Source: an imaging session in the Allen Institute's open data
# Visual cortex dims when a running mouse stops, and stays sharp when it runs without working

The mouse in this session did its job at a run. For 40 minutes it covered nearly 40 cm a second, watched pictures flash by, and braked to a standstill whenever it earned a drop of water. Then it gave up the task and spent the rest of the hour alternately sitting and running.

Those habits pulled apart three things that usually travel together: moving, working for reward and having a wide pupil. The excitatory cells of its primary visual cortex (V1) mostly followed movement. They reported the pictures about as well when the mouse ran and ignored the task as when it ran and performed. They lost about two thirds or more of their response when it stopped, even for the one second after a correct answer.

## The circuit and the experiment

Pyramidal cells in layer 2/3 of V1 receive visual input largely through layer 4 and pass their output to higher visual areas. Their firing also depends on local inhibitory cells, and on acetylcholine and noradrenaline from deep in the brain. The same picture can therefore evoke very different activity from one moment to the next.

The Allen Institute imaged 111 of these cells, 175 µm below the surface, in a 105-day-old female mouse expressing the calcium indicator GCaMP6f. Responses are given as percentage rises in fluorescence. The neuropil, the mesh of axons and dendrites between the cell bodies, gives a second measure that pools many neurons.

One of eight natural pictures flashed for 250 ms every 750 ms, and the mouse earned water by licking when the picture changed. It knew these pictures from 11 earlier sessions. This was the first session in which flashes were occasionally left out. Five minutes of grey screen came before and after the task, and a 30-second film, shown ten times, ended the session.

Nineteen cells (17%) responded reliably, with an average rise of at least 3%, to repeats of one or two of the pictures. They are called the picture-driven cells below, and their averages lean on a few very strong responders. All measurements come from this one session, and the mechanisms offered are interpretations.

## 1. Running matters more than working

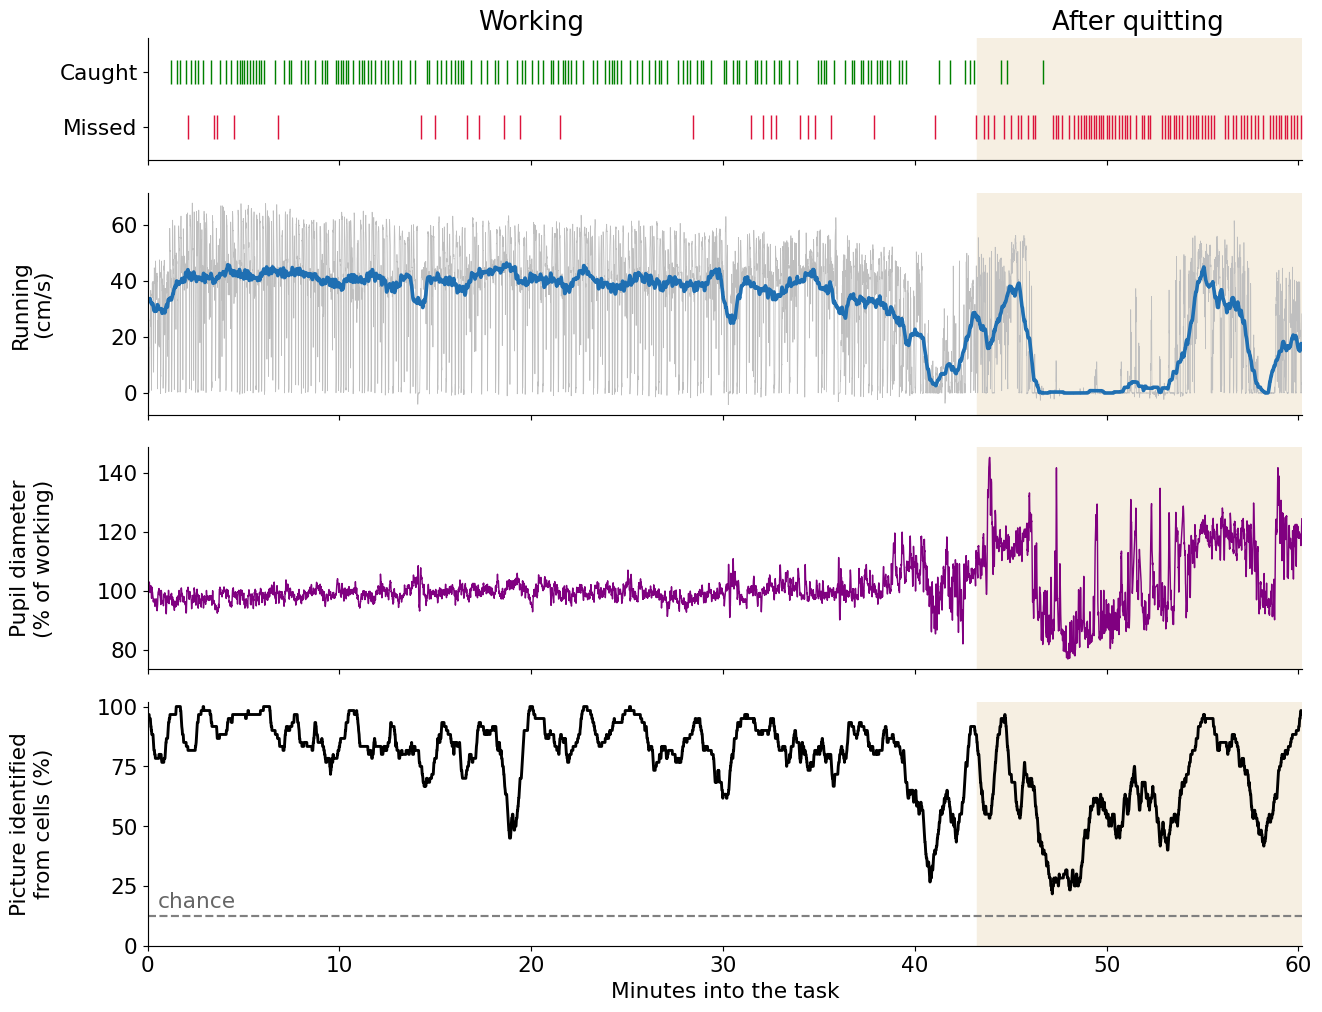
In the first 40 minutes the mouse caught 145 of 167 changes (87%). In the last 17 minutes it caught 3 of 84. The bottom trace shows how often the cells' activity on a single flash identified the picture, for stretches of flashes that the readout had not been trained on. Guessing would give 12.5%. Accuracy collapses when the mouse sits down near minute 46. It returns near minute 55, when the mouse runs again but catches nothing.

While the mouse worked and ran, the cells identified 88% of repeated flashes. When it ran after quitting, they identified 84%, and when it sat still, 45%. The picture-driven cells responded to their preferred picture with average rises of 16%, 17% and 3% in the same three states. Seventeen of the 19 were weaker during sitting than during running in the same late period. Once the mouse was running fast, speed added nothing: accuracy was 88% at both 35 and 56 cm/s.

The late recovery rules out fading of the indicator or slow drift as the cause of the collapse. Gaze does not explain it either, since accuracy during sitting stayed below 50% when the eye pointed where it had during work. Nor had the cells switched to an equally good second code, because a readout trained only on sitting did no better than 50%.

Quitting may still have had a smaller effect. Fourteen of the 19 cells were weaker in late running than during work, while a few grew much stronger and held up the average. That difference was not statistically reliable.

Better visual coding during locomotion is well known (Christensen and Pillow, 2022, Nature Communications). One proposed cause is that running excites VIP interneurons, which silence somatostatin interneurons and so release pyramidal cells. That account is incomplete, since somatostatin cells can also become more active during running (Pakan et al., 2016, eLife). The effect on response size here was about fivefold. A plausible reason is that these familiar pictures bring most cells only just to threshold, where a small loss of excitability removes most of the spikes.

## 2. Each stop to drink dims the cortex for a second or two

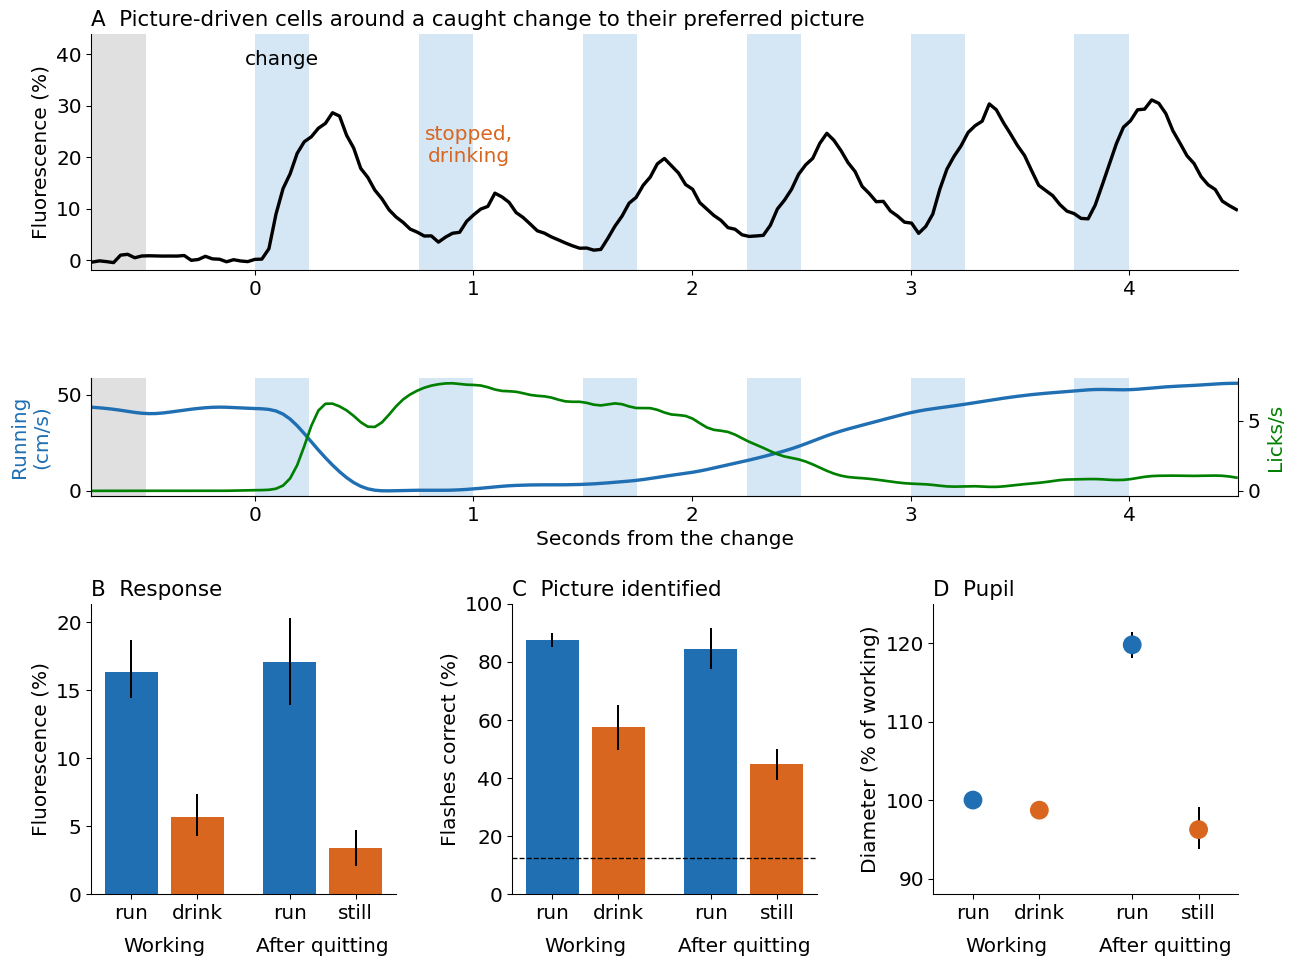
After a correct lick the mouse went from 43 cm/s to a standstill within about half a second of the change. The next flash, at 0.75 s, found it stopped and drinking (A, where shaded bands mark flashes). The picture-driven cells answered that flash with a 6% rise instead of their usual 16%, and 18 of the 19 were weakened (B, with 95% intervals). The neuropil showed no measurable rise. Identification fell to 58% (C).

Adaptation to the new picture cannot explain most of this dip. When the mouse missed a change and kept running, the next flash was identified 88% of the time, and the typical cell lost about 30% of its response, against 80% during drinking. Licking alone was not the cause, because flashes that arrived while the mouse licked on the run evoked a normal 17% rise. The eyes stayed open and steady. Braking did shift the brain slightly, but a shift of focus should not erase the response of the diffuse neuropil.

The dimming did not need a reward. Seventy flashes, mostly late in the session, arrived just after the mouse had stopped without earning water. The picture-driven cells gave only about 30% of their usual response to these, and identification was 46%.

After a drink, recovery began before the run resumed. At the flash 1.5 s after the change, the neuropil response was back to normal, identification to 84% and the cells' average to 12%. The mouse was still licking and only creeping, at 5 cm/s, and it typically did not pass 10 cm/s until 2.1 s. Even on the 26 occasions when the wheel was almost stationary, identification was 87%. Most picture-driven cells were still weakened, however, the typical one giving about 60% of its usual response. They regained full strength one flash later, when the mouse was running again.

So these cells do not simply scale their responses by wheel speed. Nor do they recover at a fixed time after braking, since they stayed weak when an unrewarded stop continued. Cholinergic and noradrenergic axons in cortex are known to become active before walking begins (Reimer et al., 2016, Nature Communications), and such a preparatory signal could start the recovery. The reward or the first small steps could also do so. The dip probably costs little in this task, where one change never immediately follows another.

## 3. The pupil tracks this circuit at rest, but not on the run

During work the pupil was remarkably steady, with a standard deviation of 3% of its diameter. After quitting this grew to 14%, largely because the pupil widened with each bout of running and narrowed with each rest. At matched running speeds the pupil was 19% wider after quitting than during work, so the best performance came with a modest pupil. The pupil had also been narrow during running on the opening grey screen, so the task itself was not what constricted it.

After quitting, pupil size predicted whether the cells would identify a flash as well as running speed did. It carried information even while the mouse sat. When it was wider than its working size, identification was 57%, against 45% for sitting overall, although the picture-driven cells remained weak at 4%.

The link failed elsewhere (panel D above). The much wider pupil of late running brought no gain in identification over work. The large dip during drinking came with a pupil only 1% smaller, perhaps because the iris is too slow to follow so brief an event. A pupil of about the same size could thus accompany either sharp or poor coding.

Pupil size is known to track both noradrenergic and cholinergic activity in cortex (Reimer et al., 2016). A reasonable guess is that practised, continuous running needs less arousal than the sporadic bouts of a sated animal, and that movement reaches V1 partly by a route the pupil does not report.

## 4. A change stands out in V1 before the mouse brakes

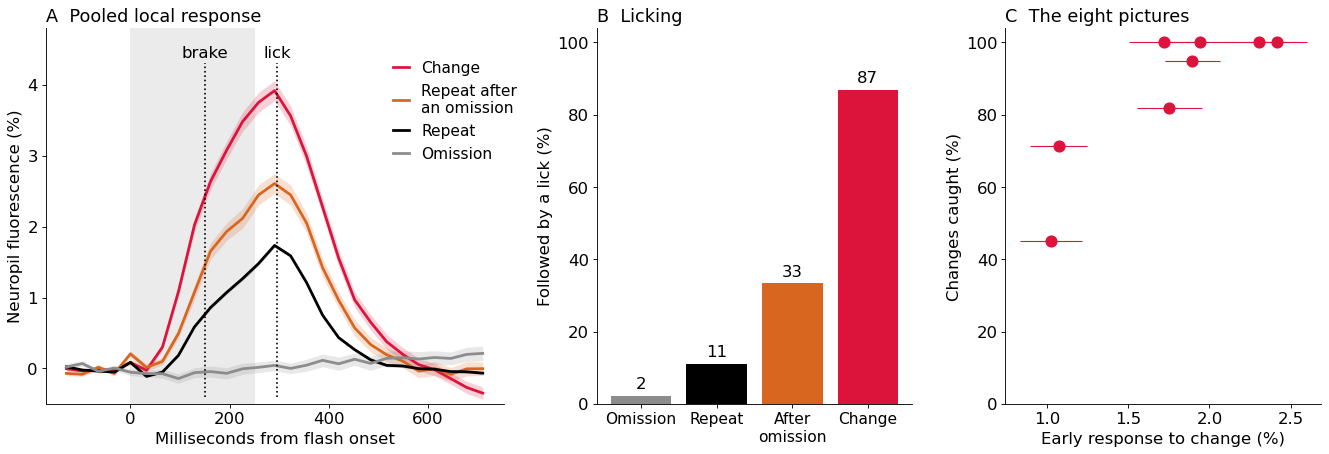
A changed picture raised neuropil fluorescence by 2.9% on average over the response, against 1.1% for a repeat (A). The two had separated by about 65 ms. The mouse began braking at about 150 ms, and its first lick came at a median of 296 ms. Its legs thus revealed the decision in half the time its tongue took.

The picture-driven cells showed a smaller advantage for changes, 22% against 16%, and they differed widely. One responded five times more to a change than to a repeat, while others preferred repeats. Cells that answer many flashes reliably are necessarily those that tolerate repetition, so they probably understate adaptation in the wider population.

The strength of the early neuropil response, between 50 and 200 ms and with stray screen light removed, predicted which pictures the mouse noticed (C). Two pictures evoked only 1.0% and 1.1%, and changes to them were caught 45% and 71% of the time. The other six evoked 1.7–2.4% and were caught 82–100% of the time. Across the eight pictures the correlation was 0.85. It was 0.79 using responses recorded during running after the mouse had quit, so the act of responding does not create it. The average of the 111 cell bodies showed no such relation.

Missed pictures were nonetheless represented. The cells correctly identified 21 of the 22 changes missed during work. One interpretation is that the mouse listened for a surge of activity rather than comparing picture identities. In keeping with that, repeats that provoked a false lick had an early neuropil response about 30% larger than comparable repeats that did not. That single-flash link was weak. It was not reliable in the cell bodies, and the early response did not predict reaction time for a given picture.

The surge faded over the session. During running after quitting, changes raised the neuropil by 1.8% instead of 2.9%, while repeats evoked about as much as during work. The decline had begun while the mouse was still working, so it may reflect time as much as motivation. It is also too small to explain the quitting. The late surge was about as large as that for the two weakest pictures during work, and the cells identified 20 of 21 changes, yet the mouse licked for only two. The decision to stop working was probably made beyond this layer.

## 5. The first missing flashes cause a rebound, with almost no surprise signal

The mouse had never before seen the rhythm break, so this session offered a good chance to find cells that signal a violated expectation. Almost none did. The neuropil stayed nearly flat through omissions, and did not rise even for the first ten. Across all 192 omissions, only one of the 111 cells responded consistently. Its fluorescence climbed by about 5% through the gap during work, and not at all when the mouse sat still. VIP interneurons are known to ramp up through such gaps (Garrett et al., 2020, eLife), so this cell may have been released from inhibition by them.

The effect came one flash later. When the same picture returned, the neuropil response was 1.8% instead of 1.1%, and it was enlarged even when the mouse did not lick. The mouse often treated that flash as a change (panel B above). It began licking after 34 of 102 such flashes (33%), compared with 11% of ordinary repeats and 2% of the omissions themselves.

This pattern is expected if synapses weaken with each repeat and recover during a pause. A longer gap then makes an old picture look partly new. A model built on depressing synapses reproduces the same errors in other mice (Hu et al., 2021, PLoS Computational Biology), and this session shows that the errors need no earlier experience of omissions. The rebound was not reliable across the 19 picture-driven cells, however, and its flash-by-flash size explained little of the extra licking. This patch of cortex is at most a small sample of what the mouse used.

## 6. The eyes wait for the drink to end, and a few cells report their movement

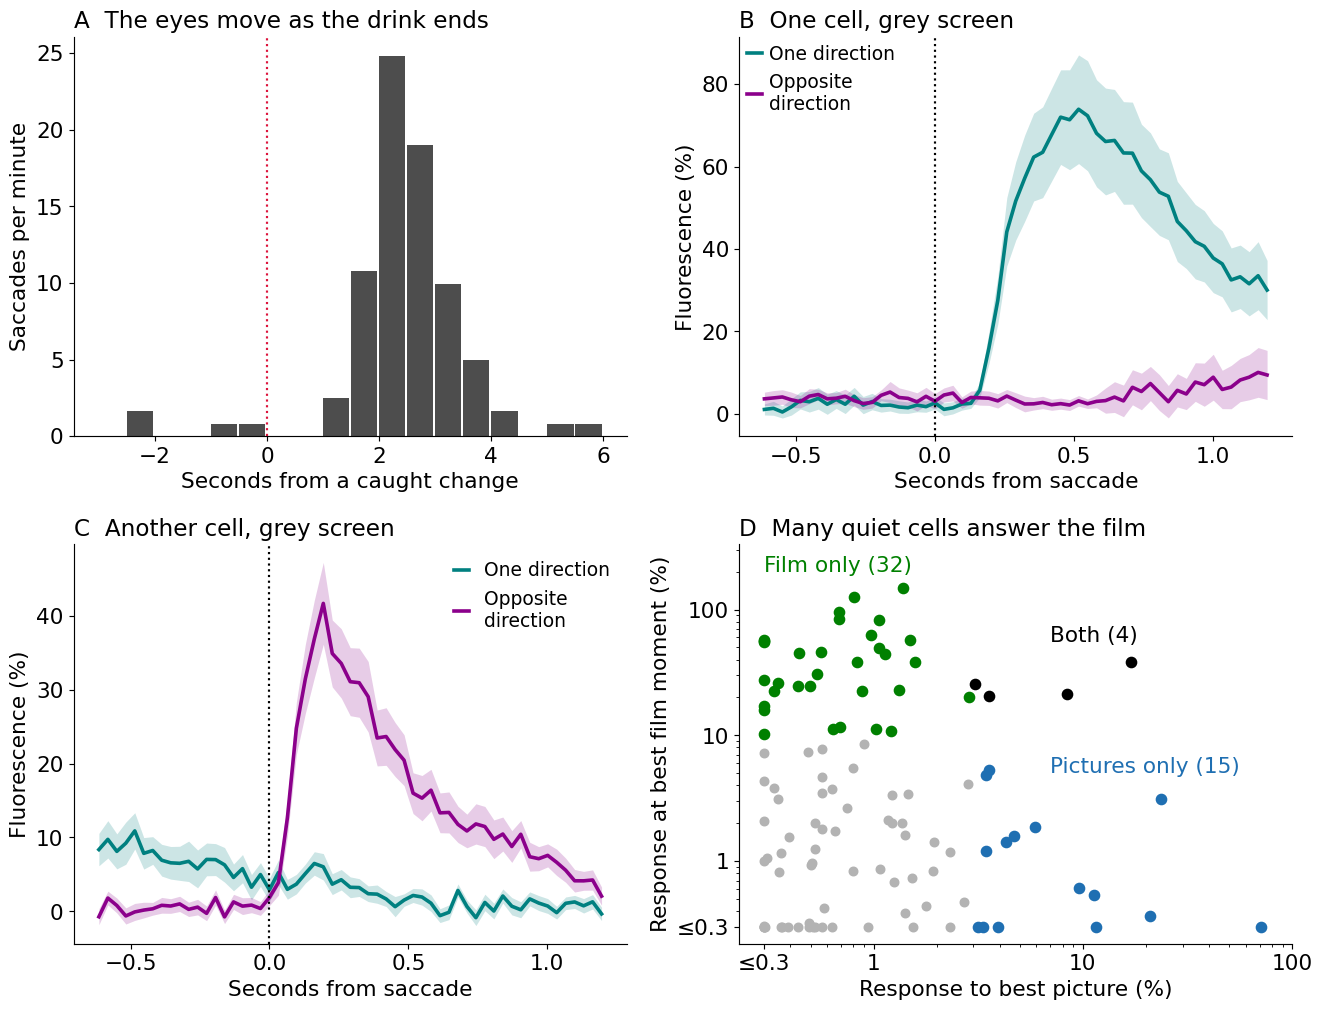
The working mouse made only 3.5 saccades, or rapid eye movements, per minute, compared with 10.5 after quitting. They clustered after rewards (A). Of 138 saccades during work, 80 (58%) fell between 1.5 and 3.5 s after a rewarded change, a window covering only 13% of the time. None fell in the first second. The eyes therefore moved mainly as the mouse set off again, when the next change was still some way off. This may be simple coupling to the start of running rather than a strategy.

Saccades drove V1 even on a blank grey screen. They raised neuropil fluorescence by 0.9%, nearly as much as a repeated picture did. Six cells responded reliably, whereas none did when saccade times were shifted at random. Three were strongly directional, rising by 25–33% on average over the response for one horizontal direction and not at all for the other (B and C show two). None of these three was picture-driven, and their responses persisted when running speed was steady. One depended sharply on context, falling from 33% on the grey screen to 2% during the task.

Mouse V1 is known to receive a direction-specific, non-visual saccade signal from the pulvinar nucleus of the thalamus (Miura and Scanziani, 2022, Nature). That input is a likely source. The edges of the screen also move across the retina during a saccade, so a visual contribution remains possible.

## 7. Many cells that ignore the pictures answer the film

The code for the eight pictures was sparse. Sixteen of the 19 picture-driven cells responded to just one picture, and the median cell produced a detectable calcium event on only 16% of that picture's repeats during running. Four responded to the picture's disappearance, reaching half their peak 60–90 ms after it went off. Together the 19 identified 84% of flashes during running, while the other 92 cells managed 48%.

Many of those quiet cells were fully capable of responding (panel D above). Thirty-six cells had a repeatable peak above 10% at some moment in the film, with a median size of 29%. Thirty-two of them were not picture-driven, and a cell's best picture response said nothing about its best film response (correlation −0.05). The median cell's rate of large calcium transients roughly tripled, from 0.5 per minute during work to 1.6 during the film, although the mouse ran for only a quarter of the film.

Stillness therefore does not close this cortex to all input. It still seemed to matter, since film responses were about half as large when the mouse sat as when it ran, which it did most in the first showings. Narrow tuning probably explains much of the difference between film and pictures, since a film offers motion and many more patterns than eight stills. Familiar pictures are also known to recruit fewer excitatory cells than new ones (Garrett et al., 2020), but this session cannot separate familiarity from content.

## 8. Neighbours share their surroundings but little of their activity

Flash-to-flash fluctuations in the neuropil were widely shared. Their correlation was about 0.6 between sites 25–50 µm apart and 0.4 beyond 200 µm. The cell bodies in that neuropil were almost independent, with correlations below 0.02 at both distances. Part of this contrast is built in, because the neuropil averages many neurons and removing its light from the cells also removes some truly shared activity. Nearby cells were no more alike than distant ones in which film moments they preferred.

This fits the intermingled arrangement of preferences known in rodent V1. One plausible picture is that each cell draws on its own selection of a shared pool of inputs and fires only when that selection is strongly driven. A common change in excitability, such as the one that accompanies stopping, can then weaken nearly all the responsive cells at once, even though each reports something different.

